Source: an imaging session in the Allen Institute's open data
# The neuron that was meant to earn the water responded to drinking it

For half an hour, one neuron in the motor cortex of a mouse controlled a water port. The brighter the cell's calcium signal, the faster the port slid toward the mouth. The mouse collected water on all 164 trials it completed, which looks like mastery of a brain-computer interface.

Yet the neuron was relatively quiet while the port approached, and became most active after the water arrived. Its signal was so faint that random flicker in the measured light was enough to bring the port in. The session therefore says little about willed control of a cell. It does show how a few cells in motor cortex behave as an animal waits for water, drinks and stops drinking, and how that pattern changes over many rewards.

## The circuit and the task

The cells lay 125 µm below the surface of primary motor cortex, in upper layer 2/3. Neurons in this layer combine sensory and thalamic input, excite one another and feed the deeper cells that send commands out of the cortex. The mouse, a male nearly five months old, expressed the red calcium indicator jRGECO1a, which in such lines labels cortical pyramidal neurons (PLoS One, 2018; PMC6181368). It had also received a virus aimed near the locus coeruleus, the source of cortical noradrenaline. The 19 hand-picked signals described here were largely independent of one another, and I treat them as cortical cells rather than noradrenergic axons, although their colour channel is not recorded. The smallest may be dendrites. One was the "conditioned neuron" that drove the port, and the other 18 are its neighbours.

On each trial the port withdrew and a tone sounded. Whenever the conditioned neuron's brightness exceeded a threshold, the port stepped forward. It had 10 s to travel about 6 mm, after which a lick released water. The next trial could not start until a 2 s drinking period had passed and the cell's signal had stayed low for half a second.

In published work on this task, the conditioned neuron raises its activity within tens of trials, mostly in the last second before reward, while most surrounding cells change little (bioRxiv preprint, 2026; PMC12991118). How much practice this mouse had is not recorded.

Percentages below are changes relative to a cell's own slowly varying mean brightness. Light from surrounding fibres is included, which dilutes a cell's own changes and can add small shared ones. Values after ± and shaded bands are standard errors unless labelled otherwise. Licking and brain displacement were measured, but pupil size, running and limb movement were not available.

## The conditioned neuron is active at the wrong time

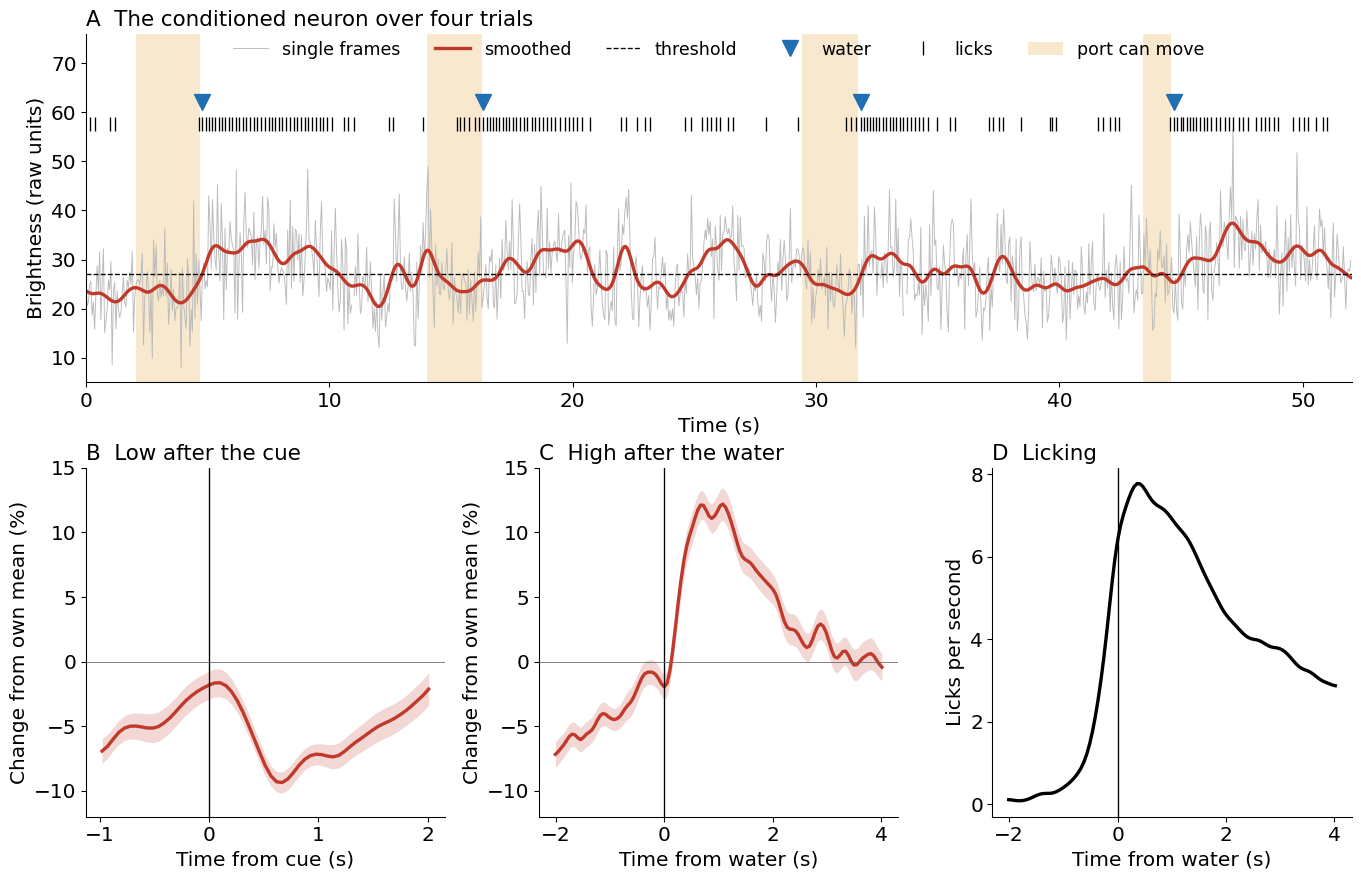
While the port could move, the conditioned neuron sat on average 7% below its mean, partly because trials could begin only after a lull. It gave a small bump at the cue, then fell to its trough about 0.6 s later and drifted back up. After water it climbed quickly, reaching half its rise in 0.3 s and holding a peak until a little past 1 s. From the last second of the approach to the height of drinking it gained 14 ± 1%.

The cell was brighter during drinking than during the preceding approach on 144 of 164 trials. The approach occupied 22% of the session but contained only 10% of the cell's above-threshold signal. The drinking response was already present in the first ten trials (17 ± 5%), so it was not built up gradually during this half hour.

In the published task, activity after reward is interpreted as the lingering tail of the burst that earned it. That account does not fit here, because the steep rise began after the water. Brain movement explains only part of it. The tissue shifted by about 1 µm around reward, which probably contributed 3 to 5 of the 14 percentage points and leaves about 10. The neighbours as a group dimmed by 1% at that moment, which rules out a general brightening of the tissue.

The likeliest explanation is that the cell already received input related to the mouth, or to the posture of drinking, and that the interface was attached to a neuron with another job.

## Photon noise was enough to deliver the water

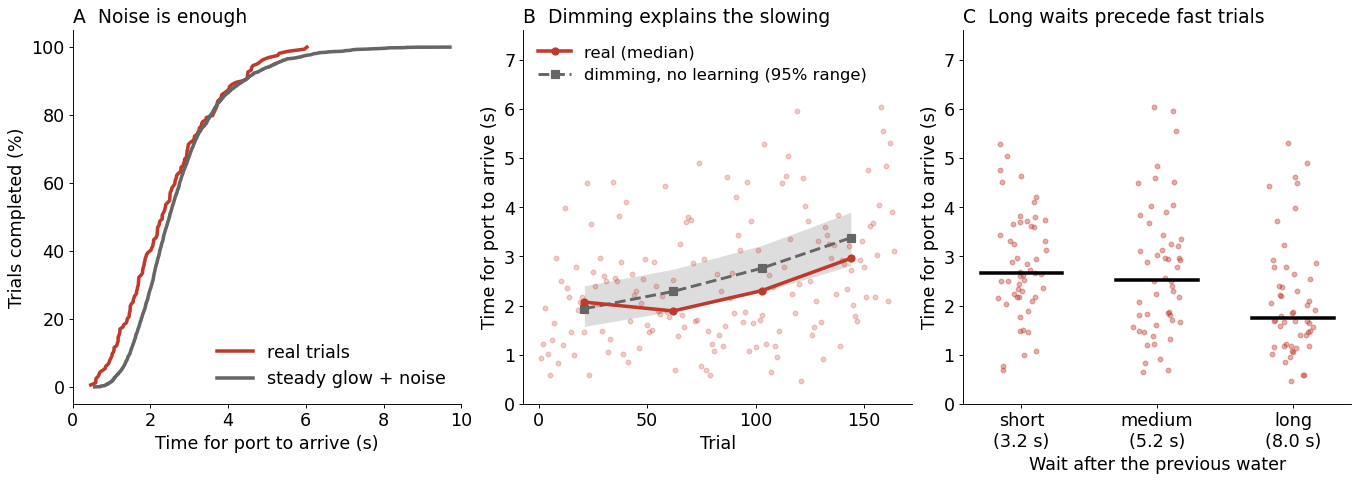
The port really did follow this cell. Its frame-by-frame brightness predicted the port's arrival time with a rank correlation of 0.88, against at most 0.33 for any neighbour. But the brightness jumped by about 22% from chance alone in each frame, and these jumps made up roughly 87% of its variance during the approach. Across the 19 cells, the jitter scaled with brightness and size almost exactly as expected from counting few photons. One possible cause is the listed excitation wavelength of 920 nm, well short of the 1,040 to 1,100 nm used when these mouse lines were characterised.

Upward jumps pushed the port forward, and downward jumps did not pull it back. So although the cell's average level during the approach was below threshold, 27% of frames exceeded it, and the port advanced like a ratchet.

A simulated cell with the same average glow and the same noise, but no bursts at all, succeeded on more than 99% of trials. Its median time was 2.5 s, against 2.3 s for the real neuron (panel A). The real signal, replayed from random moments in the session, took about 1.5 s, though such moments do not have to follow a lull. The experimenter had also made the port nearly five times more sensitive than an earlier saved setting. At that earlier setting, simulated noise took about 6 s but still won about 95% of trials.

The animal was thus in something close to a Pavlovian situation: a tone, an approaching port, and water a few seconds later. If plasticity depends on outcomes differing according to what a cell does, this circuit received little instruction.

## The cell holds up the next trial, and a long wait precedes a fast one

The neuron's activity mattered more after the reward, because the task waited for it to fall quiet. The median wait from water to the end of the trial was 5.3 s, about twice the minimum. The excess added up to 11 of the session's 30 minutes, although noise also contributed to these delays. Stronger drinking responses went with longer waits (correlation 0.28).

The wait carried over into the next trial (panel C above). After waits that were short for that part of the session, typically 3.2 s, the port took a median of 2.7 s to arrive. After long waits, typically 8.0 s, it took 1.7 s. The correlation was −0.33 with slow trends removed, stronger than for any shifted pairing of trials, and it appeared in both halves of the session. It was gone two trials later and absent between a trial's own approach and wait, which argues against slow drift in brightness. A simulated cell with ordinary fluctuations lasting a few seconds gave only about −0.1.

Some state of the cell therefore seems to outlast the pause between trials. A long wait may mark an excitable spell that a half-second lull does not end. Alternatively, the cell may be depressed for several seconds after drinking, so that an early cue catches it at a bad time. The evidence for either is thin, since the cell's level at the next cue was only weakly related to the wait (0.14). Neither the previous drinking response nor the length of the previous lick bout predicted the next trial's speed.

## Some neighbours mark the cue, the approach and the end of drinking

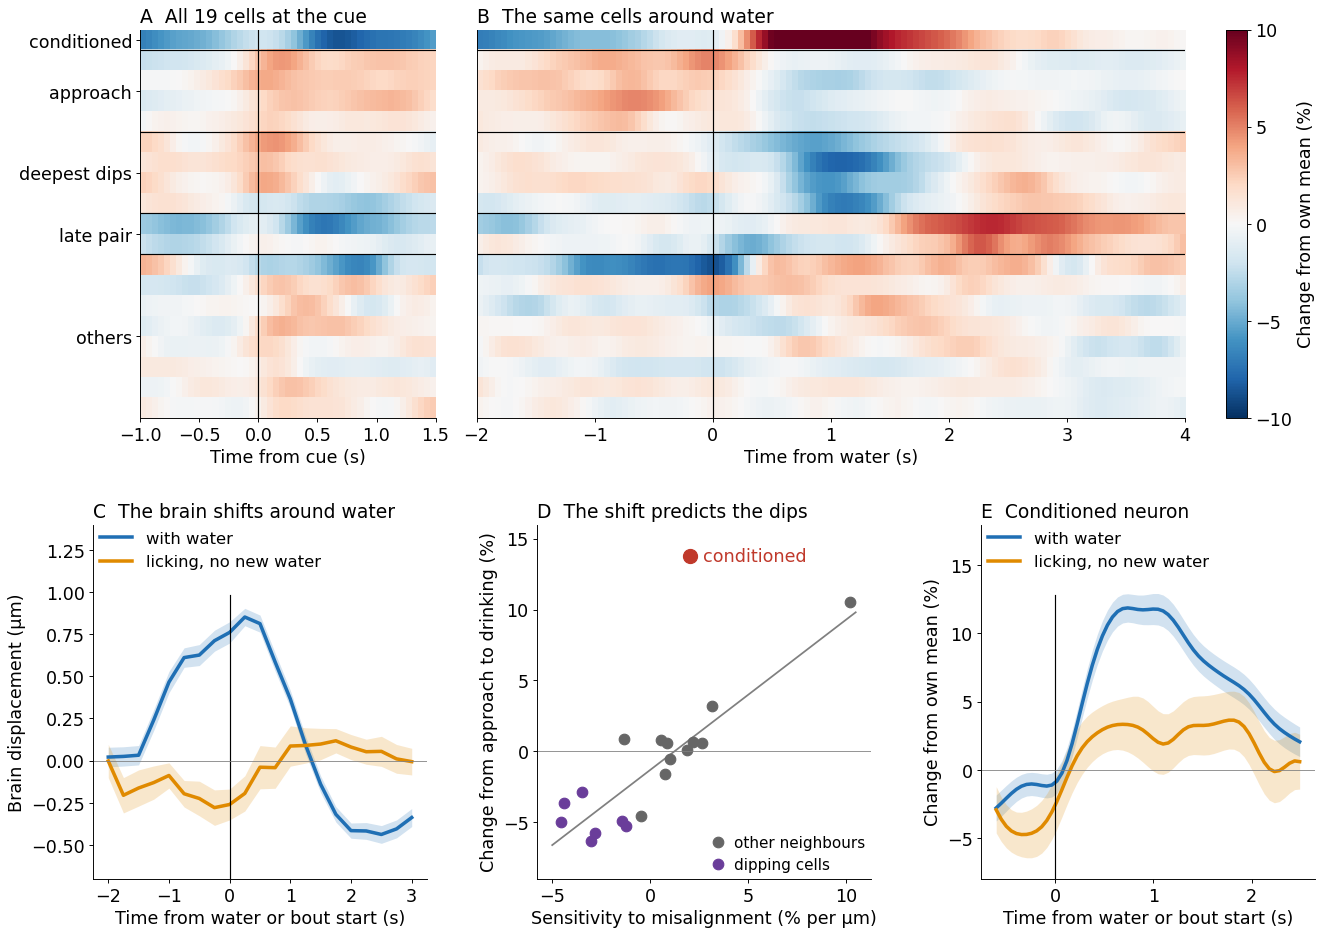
Faint as the signals were, 12 of the 18 neighbours had a time course around reward that repeated between odd and even trials more closely than chance allows. Their changes formed a sequence, with some cells taking part in more than one stage (panels A and B).

Seven neighbours brightened by 2 to 6% at the start of the trial, peaking about 0.15 s after the tone, and two dimmed. Most of the rest brightened a little too, so some of this light may come from surrounding fibres. The port withdrew just before the tone, and either could be the trigger. Four cells were 1.5 to 4% above their means during the last second of the approach, and all four fell once water came. These had the timing that the task asked of the conditioned neuron. Finally, as licking slowed, a late pair of cells rose by 4% and 6% between 2 and 3.5 s after water.

The approach and late responses kept most of their size when brain movement was allowed for. A plausible reading is that these cells follow successive actions: orienting, straining toward the port, and readjusting after a drink. Without video, the assignment of movements remains a guess.

## An apparent silencing during drinking is largely the brain moving

While the conditioned neuron peaked, seven neighbours dipped by an average of 3.6%, reaching their lowest point about 1 s after water. They included three of the four approach cells. It is tempting to think that drinking cells silence their neighbours through local inhibitory neurons.

But the brain itself was moving. It slid almost 1 µm as the port arrived and had swung back past its resting place by about 1.5 s after water (panel C above), perhaps as the mouse strained forward and then settled. The microscope realigned its measuring outlines with the tissue only once a second, so the cells slipped briefly out of register. Each realignment made a cell's brightness jump, revealing whether such a slip brightens or dims it.

This sensitivity, measured well away from rewards, predicted how each neighbour changed from approach to drinking, with a correlation of 0.9 (panel D). Misalignment accounts for roughly half of the dip, perhaps more, and most of the remainder is a slight dimming shared across the neighbours. The conditioned neuron stands far above this relation. The size of its response also did not predict the depth of the dip on the same trial (correlation 0.00). The dip is therefore not good evidence of inhibition.

## Licking recruits the conditioned neuron without fresh water

The mouse often returned to the port several seconds after a reward and licked again without receiving more. These bouts help to separate licking from getting water, and the brain moved only about a third as much during them (panels C and E above).

In some 40 such bouts with at least four licks in the first second, the conditioned neuron rose by 8.8 ± 2.5%, compared with 12.6 ± 1.1% for rewarded licking measured the same way. It started lower and peaked lower, and the licking was slower, at about 5 licks per second against nearly 8. Shorter bouts left no sustained rise (0.1 ± 1.4%). On rewarded trials, the cell stayed brighter around 2 s after water when the mouse was still licking quickly (correlation 0.37). Fresh water was therefore not needed. Something similar is known from rat medial frontal cortex, where many apparently reward-related neurons follow bouts of licking (Frontiers in Neuroscience, 2013; PMC3622888).

The seven dipping cells stayed within 1% of their means on average during these bouts, as expected if their dip depends largely on the brain's shift.

One observation goes against a simple tongue command. On 55 trials the tongue reached the approaching port at least 0.35 s before water. The cell showed no clear response to those first licks (0.5 ± 1.6%) and rose above its mean only after the water. Such trials are biased, because a quiet cell is what leaves the port lingering just within reach. Even so, the neuron may prefer sustained licking at a nearby spout, or the mouth sensations that go with it, to reaching with the tongue.

## As drinking shortens, the late pair loses its delay

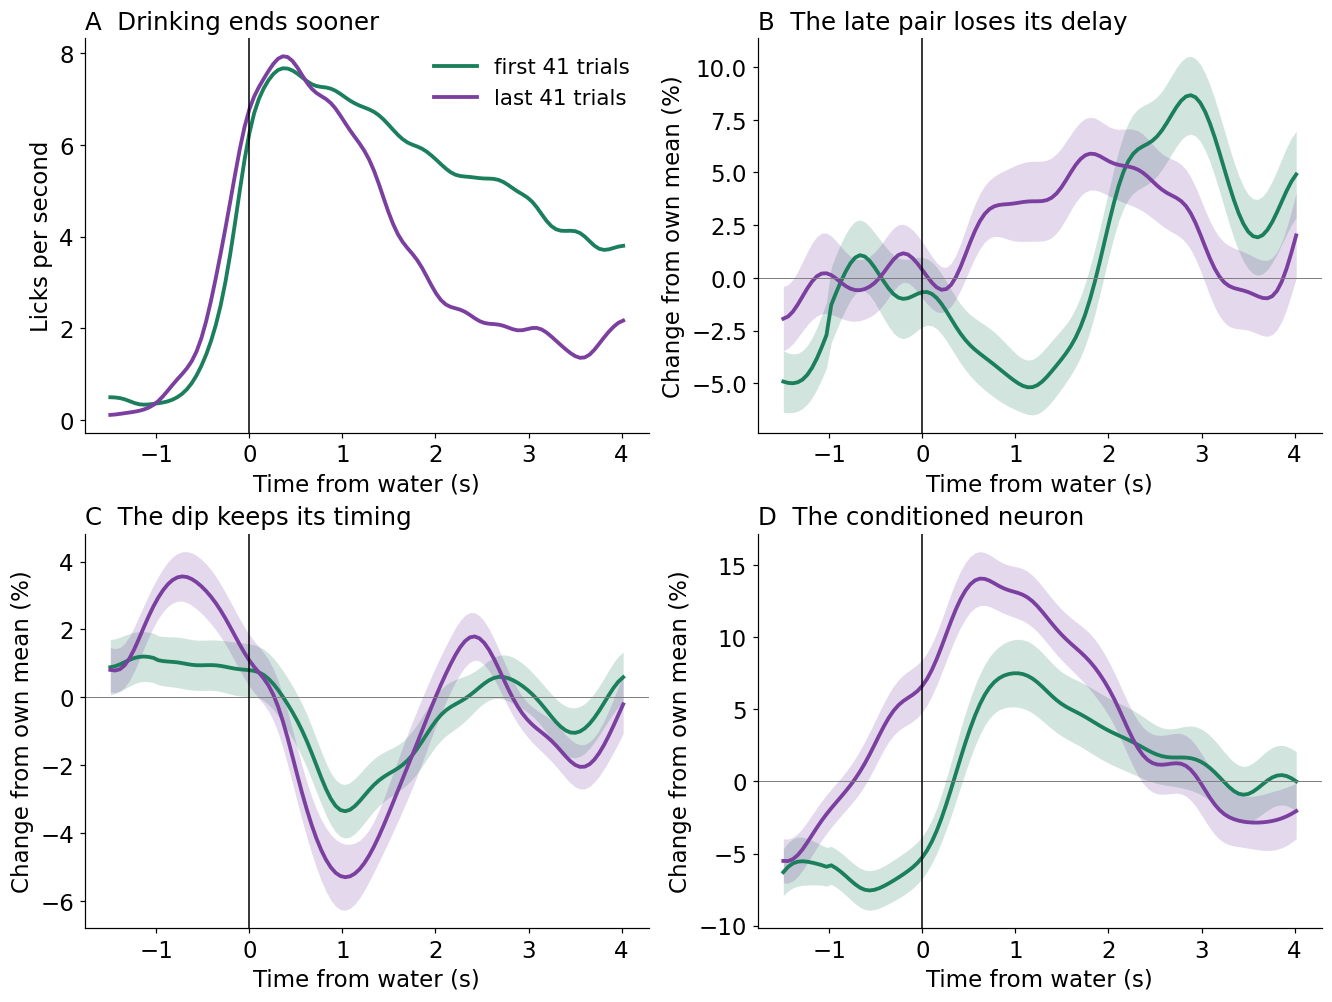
The mouse began each drink just as briskly at the end of the session as at the start, at nearly 8 licks per second, but it gave up sooner. The median unbroken bout shrank from 3.9 s in the first 41 trials to 1.8 s in the last 41. Growing satiety is the obvious explanation, though the mouse may also have learned that further licks bring nothing. The trials were also ending sooner, with the median wait after water falling from 7.4 to 4.0 s.

The late pair changed too. Early in the session these cells sat below their means during drinking and rose only afterwards, passing half height at 2.0 s. In the two middle quarters they did so at 1.4 s, and in the last at 0.6 s. That last estimate is loose, with a 95% interval of 0.5 to 1.7 s. The underlying trend is firmer: their level about 1 s after water went from 4.7% below their mean to 3.8% above it, rising in every quarter. Both cells shifted, and brain movement accounted for a tenth of the change at most.

The conditioned neuron's step up at drinking showed no significant trend, at 14% in the first quarter and 11% in the last. The seven dipping cells reached their trough between 0.9 and 1.0 s in every quarter. Their dip deepened from about 3 to 5%, while the brain's swing around water grew from 0.8 to 1.5 µm.

The conditioned neuron thus kept responding to each drink, while the late pair changed over the course of many. My guess is that eager drinking suppresses the late pair, along with whatever movement it serves, and that this suppression weakens as thirst fades. These cells are not a simple stop signal, however. Among nearby trials, their early activity did not predict which bouts would be short (correlation 0.04). With only two cells, a coincidence of two slow trends cannot be excluded.

## Dimming explains the slowing, and learning remains unproven

By the usual measure the mouse got worse. The port's median travel time grew from 2.1 s in the first quarter to 3.0 s in the last. But the whole field dimmed by about 12%, probably through bleaching or drift in focus, while the threshold stayed fixed. A simulated cell with the real neuron's average responses, slow fluctuations and noise, dimming with the field but learning nothing, slowed to 3.4 s, with a 95% range of 2.8 to 3.9 s. The real trials lay toward the fast edge of that range (panel B of the second figure). The same dimming reproduced the shorter waits after water, since a fainter cell falls below threshold sooner.

The conditioned neuron did change in the useful direction. Relative to its neighbours' overall brightness, its level during the approach gained 4.7 ± 1.6% across the session. In the last second before water it went from 7% below its mean to 2% above, so that late in the session its rise began before the reward (panel D above). This is the same period of the trial in which published conditioned neurons change as they learn.

But a dimmer cell needs a larger real fluctuation to finish a trial, so the task itself increasingly selects moments of high activity just before reward. Through this selection the simulated cell showed over half of both gains, and by chance it matched the real approach gain in about one run in six and the last-second gain in about one in fifteen. Individual neighbours also dimmed by anywhere from 0 to 22%, a spread larger than the gain. And one neighbour with no control over the port increased its approach activity about as much, while several others lost nearly as much.

The neuron may have begun to shift its drinking-related activity forward into the period when it was useful, but nothing in this one session in one mouse requires it. Through the last quarter, the cell's largest response still came after the water.

